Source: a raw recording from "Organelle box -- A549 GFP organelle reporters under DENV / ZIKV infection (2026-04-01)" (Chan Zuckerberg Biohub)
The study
Live A549 human lung adenocarcinoma cells, each well carrying one GFP-tagged organelle marker, were imaged in 3D every 6 h on a spinning-disk confocal in uninfected, Dengue-virus-infected and Zika-virus-infected wells.

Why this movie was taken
It is one of 17 Dengue fields with the TOMM20 marker (wells B3, B4; this one B3), collected alongside Zika and uninfected fields for comparison; it was not chosen for any event. Left: GFP-tagged TOMM20 (mitochondrial outer membrane), grey, a maximum projection that may not span the cells' whole depth, gamma 0.7, fixed contrast; the brightest parts can saturate. Right: label-free phase of the same field, one plane, reconstructed from brightfield. Four frames at 0, 6, 12 and 18 h after the first; filming began a few hours after virus was added, exact time and dose not given. 0.352 µm per pixel. No channel shows which cells are infected. Cells can move, divide or detach unseen between frames; bleaching, drift and focus are uncorrected. Fields of one well may overlap and are not independent replicates.

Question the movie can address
Do the mitochondrial signal, cell shape or cell coverage change over 18 h in a Dengue-exposed well, and how does this compare with the Zika and uninfected fields?

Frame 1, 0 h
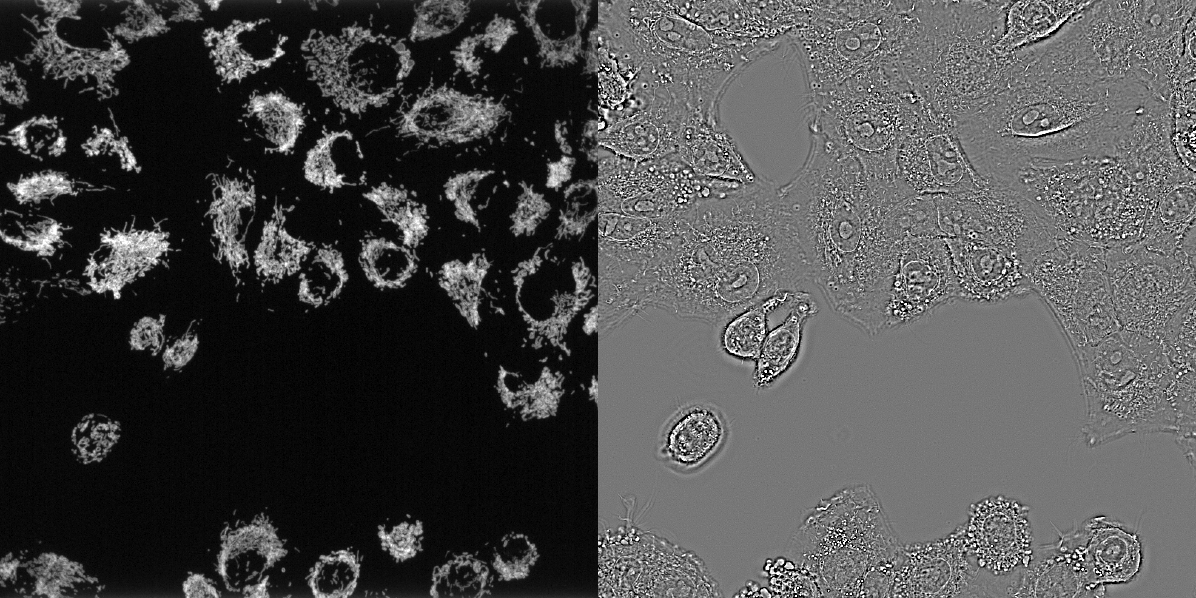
These A549 cells form a flat, subconfluent epithelial sheet whose mitochondria are outlined by TOMM20, a receptor of the TOM complex that imports nuclear-encoded proteins across the outer membrane. Fusion by mitofusins and OPA1 and fission by DRP1 normally set the network's shape, while microtubule motors set its position. The outer membrane also carries MAVS, which relays detection of viral RNA to interferon genes. Dengue replicates on remodelled ER, which contacts mitochondria; other studies report both elongation through reduced DRP1 activity and fragmentation through mitofusin cleavage. This series asks whether mitochondria, cell shape or coverage change in an exposed well.

At this early stage most cells look healthy: they are spread, with clear nuclei and nucleoli, and their mitochondria form dense tubules around or to one side of the nucleus, with a few long strands reaching outward. The thin lamellae bordering cell-free areas hold few mitochondria. TOMM20 brightness varies between cells, probably through expression or thickness. Two small adjoining cells in the gap may be recent daughters, and a rounded neighbour with patchier mitochondria could be dividing, loosely attached or stressed. Some cells carry prominent vesicles, but nothing here identifies infection, and early viral replication could be under way without visible change.

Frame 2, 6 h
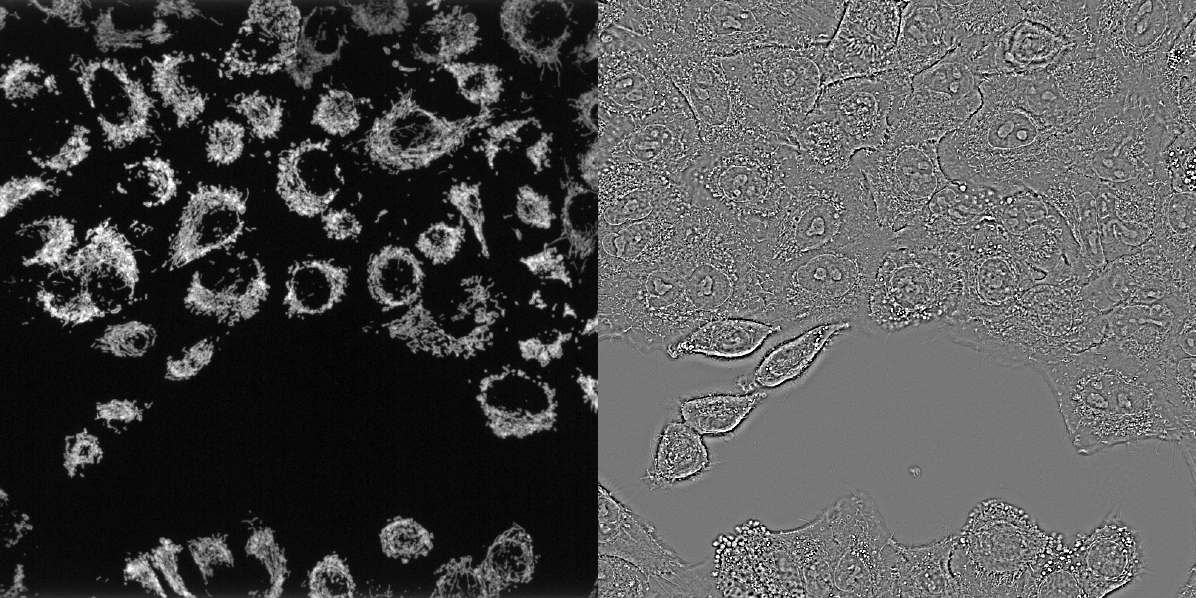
The sheet is still growing and motile: over these six hours its cells closed the oval opening in the upper layer, probably by extending actin-driven lamellae and re-forming contacts, while the large gap below stayed mostly open. Where the lone rounded cell sat there are now two small, attached cells, which favours the earlier idea that it was preparing to divide, although migration is not excluded. With the earlier pair they form a loose chain of four spindle-shaped cells, so these cells have spread and begun to migrate.

The mitochondria remain abundant tubules. Several cells now have them packed in rings or crescents around the nucleus, many as short segments, yet a large cell still holds long, aligned filaments. That could reflect cell shape, the cell cycle or a mild tilt toward fission. Cells have moved too far to follow each one, and I see no uniform fragmentation, widespread rounding or cell loss, so dengue has no clear visible effect yet.

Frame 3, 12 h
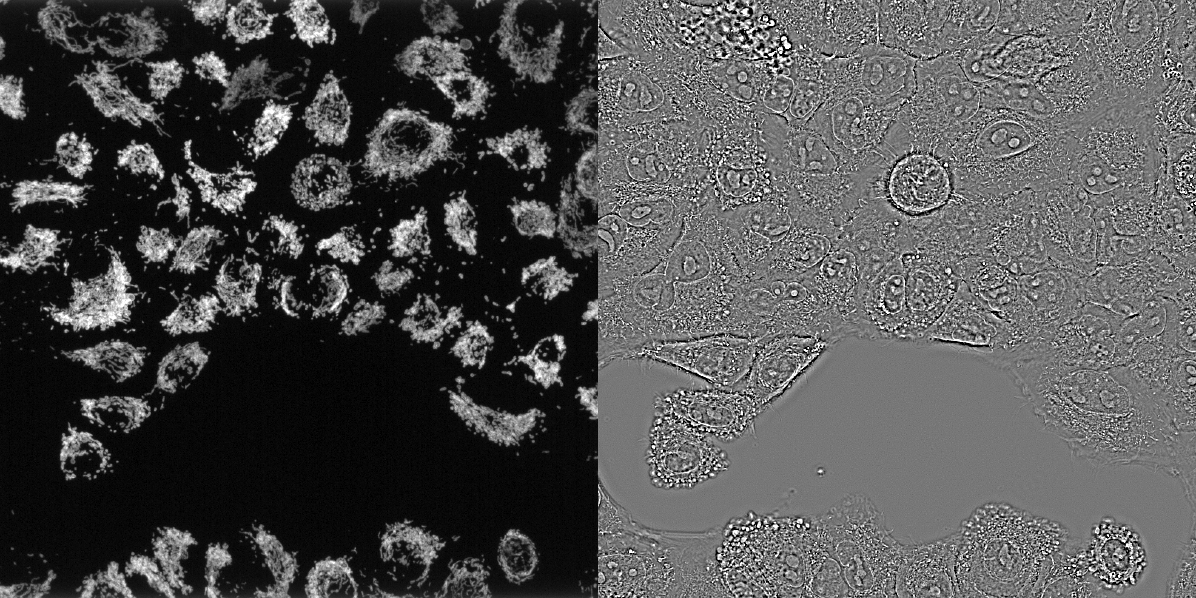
The sheet is still spreading and packing more tightly, with cells covering about 82% of the field: where a few broad cells lay, there are now more, smaller mitochondrial clusters, including adjoining pairs that could be daughters, although cells moving in would look similar. Several nuclei are now bent, notched or budded. One cell within the sheet has rounded up, with fine spikes like retraction fibres and short mitochondria dispersed through a disc. This fits mitosis, when CDK1 activates DRP1 and fragments the network [PMC10378656], better than viral damage, though detachment is possible.

The four-cell chain has spread, and its upper pair now touches the sheet edge, but the gap remains largely open. The lower pair now has vesicle-rich or blebbed margins, and a cell across the gap has become rounder and more vesicular; stress is possible, but similar margins were present from the start and also occur in an uninfected field. A coarse granular clump has appeared over cells whose mitochondria remain tubular, so it is probably remains of a dead cell lying on the living ones.

The mitochondria that lie apart from the dense clusters have become less elongated, their mean length-to-width falling from 2.4 at 0 h to 2.1, and some form small loops, while elongated cells keep long filaments. This is a mild shift toward shorter mitochondria, short of general fragmentation. An uninfected field changed less by this time (2.3 to 2.2, within error), but one field cannot separate dengue from crowding.

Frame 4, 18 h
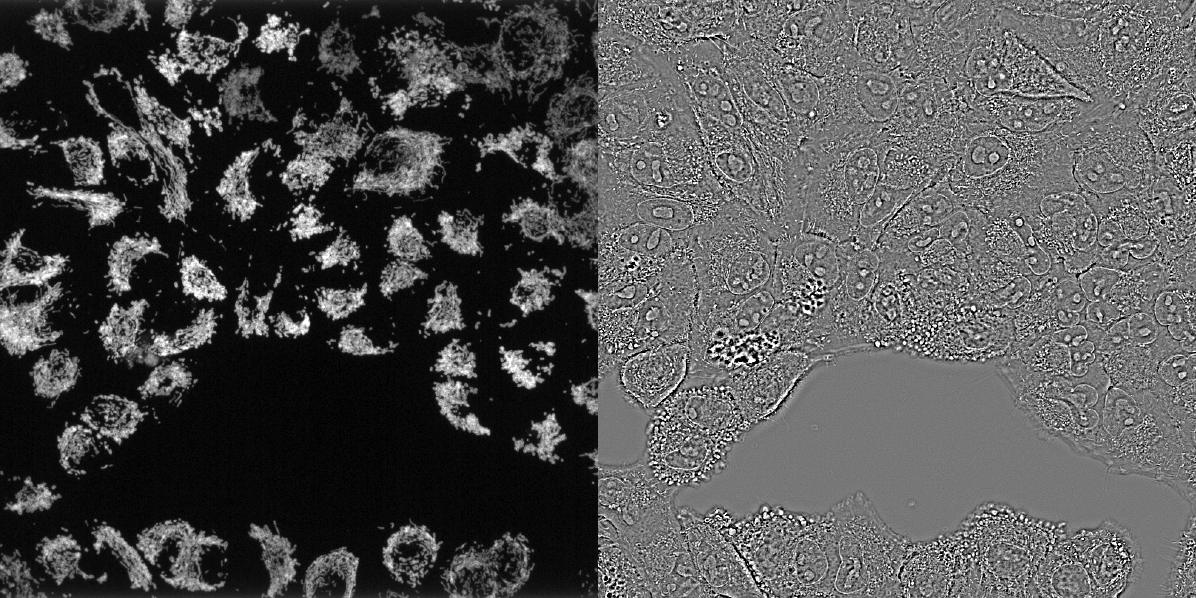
The cells' nuclei have changed shape. In a crowded patch of the upper sheet beside the gap, about eight nuclei are now lobed, horseshoe-shaped or notched, each lobe with its own nucleoli, and compact mitochondrial clusters sit in granular cytoplasm against the indentations; at 0 h nuclei here and elsewhere were mostly smooth ovals. Packing, or cytoskeletal pull around the centrosome, could fold a nucleus this way. In other work dengue and Zika gather ER into large perinuclear replication compartments, which for Zika grow from about 16 h after infection [PMC10754076], so a viral mass pressing on the nucleus is also possible. A few similar nuclei in an uninfected field mean the shape alone does not mark infection.

The sheet keeps spreading, to about 86% of the field. The former chain cells now bridge the upper and lower sheets on one side, separating a small pocket that runs out of view. The vesicular, rounded cell across the gap has probably flattened against its neighbours, which weakens the idea that it was dying. The spiky round cell is gone and flat cells occupy its place; this fits completed mitosis, though detachment is not excluded.

Two coarse, dark granular clumps lie on or within the sheet, and one overlaps a diffuse TOMM20 haze instead of tubules. They are probably remnants of dead cells. Virus-induced death and ordinary turnover would look alike.

Most cells keep dense short tubules, while an elongated cell holds long, aligned filaments, so shape still seems a strong influence. The loose mitochondria remain shorter than at the start (mean length-to-width 2.2 against 2.4), and by now an uninfected field has reached the same value (2.1), so this modest shortening needs no dengue effect.

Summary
These A549 cells maintain an epithelial sheet by spreading, migrating and dividing, while fusion, fission and microtubule motors arrange the mitochondria outlined by TOMM20. At 0 h the cells held perinuclear tubules and bordered two cell-free areas. By 6 h they had closed the smaller opening, and two attached cells occupied the site of a lone rounded cell, probably its daughters. By 12 h the sheet was more crowded, with smaller mitochondrial clusters. One round, spiky cell with dispersed short mitochondria was probably in mitosis, when CDK1-driven DRP1 activity normally promotes fission. By 18 h flat cells occupied its place, the chain cells bridged part of the remaining gap, and about eight nuclei in a crowded patch had become lobed or horseshoe-shaped around compact mitochondrial clusters.

Mitochondrial form followed cell geometry strongly: compact cells had dense short tubules, whereas elongated cells kept long, aligned filaments, even at 18 h. On top of this, mitochondria outside the clusters became modestly shorter with time. Granular clumps suggest that a few cells died, but the sheet as a whole gained area and probably cells. Dengue's contribution remains hidden because infected cells are unmarked.

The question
The movie and the comparison fields answer this partly. Coverage here rose from about 70% to 86%: the oval opening closed between 0 and 6 h, and the large gap kept narrowing. Coverage also rose in four other virus-exposed fields (two Dengue, two Zika) and in the one uninfected field with TOMM20 that was compared, so dengue did not visibly stop spreading. Loose mitochondria shortened (mean length-to-width 2.4 to 2.2), but they did so in every field, including Zika and uninfected (2.3 to 2.1 in the latter), which favours crowding or time in culture. TOMM20 brightness within mitochondria stayed steady here. It fell in the uninfected field, whose image also became less sharp, so that contrast is not safe evidence of a viral effect. Cell and nuclear shape changed most: isolated cells spread and joined the sheet, and lobed nuclei appeared by 18 h. Lobed nuclei also occur in other virus-exposed fields and, more sparsely by eye, in the uninfected one; fields differ in focus and crowding, so this is a lead and not a result. Without infection labelling, a weak effect, few infected cells and an early stage cannot be separated.

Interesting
1. Nuclei become lobed and cup the mitochondrial clusters by 18 h. Viral replication compartments crowding the nucleus, cytoskeletal pull or simple packing could each do this; the shape change is convincing, the cause open. Live nuclear-envelope and ER markers with viral double-stranded RNA staining, in density-matched infected and uninfected wells, would test it.

2. Vesicle-rich or blebbed margins persist in cells facing the gap, and the lower chain cells acquire them by 12 h. They could be lipid droplets, endosomes, surface blebs or stress vacuoles. The edge association is moderately convincing; a dengue link is doubtful because similar margins existed at 0 h and in uninfected cells. Lipid, membrane and endosome dyes with viral-antigen staining would test this.

3. The probable daughter pairs stay together and join the sheet as a group. Retained cadherin contacts could coordinate their migration, though lineage is only moderately certain. Imaging every 10 minutes with a nuclear marker, with and without E-cadherin blockade, would test it.

4. A granular clump at 18 h overlaps diffuse TOMM20 haze, perhaps a dead cell's remnant being engulfed by neighbours. Death is likely, engulfment speculative, and out-of-focus signal could contribute. Caspase and membrane-integrity dyes, z-sections and dengue antigen staining would reveal the cause and fate.

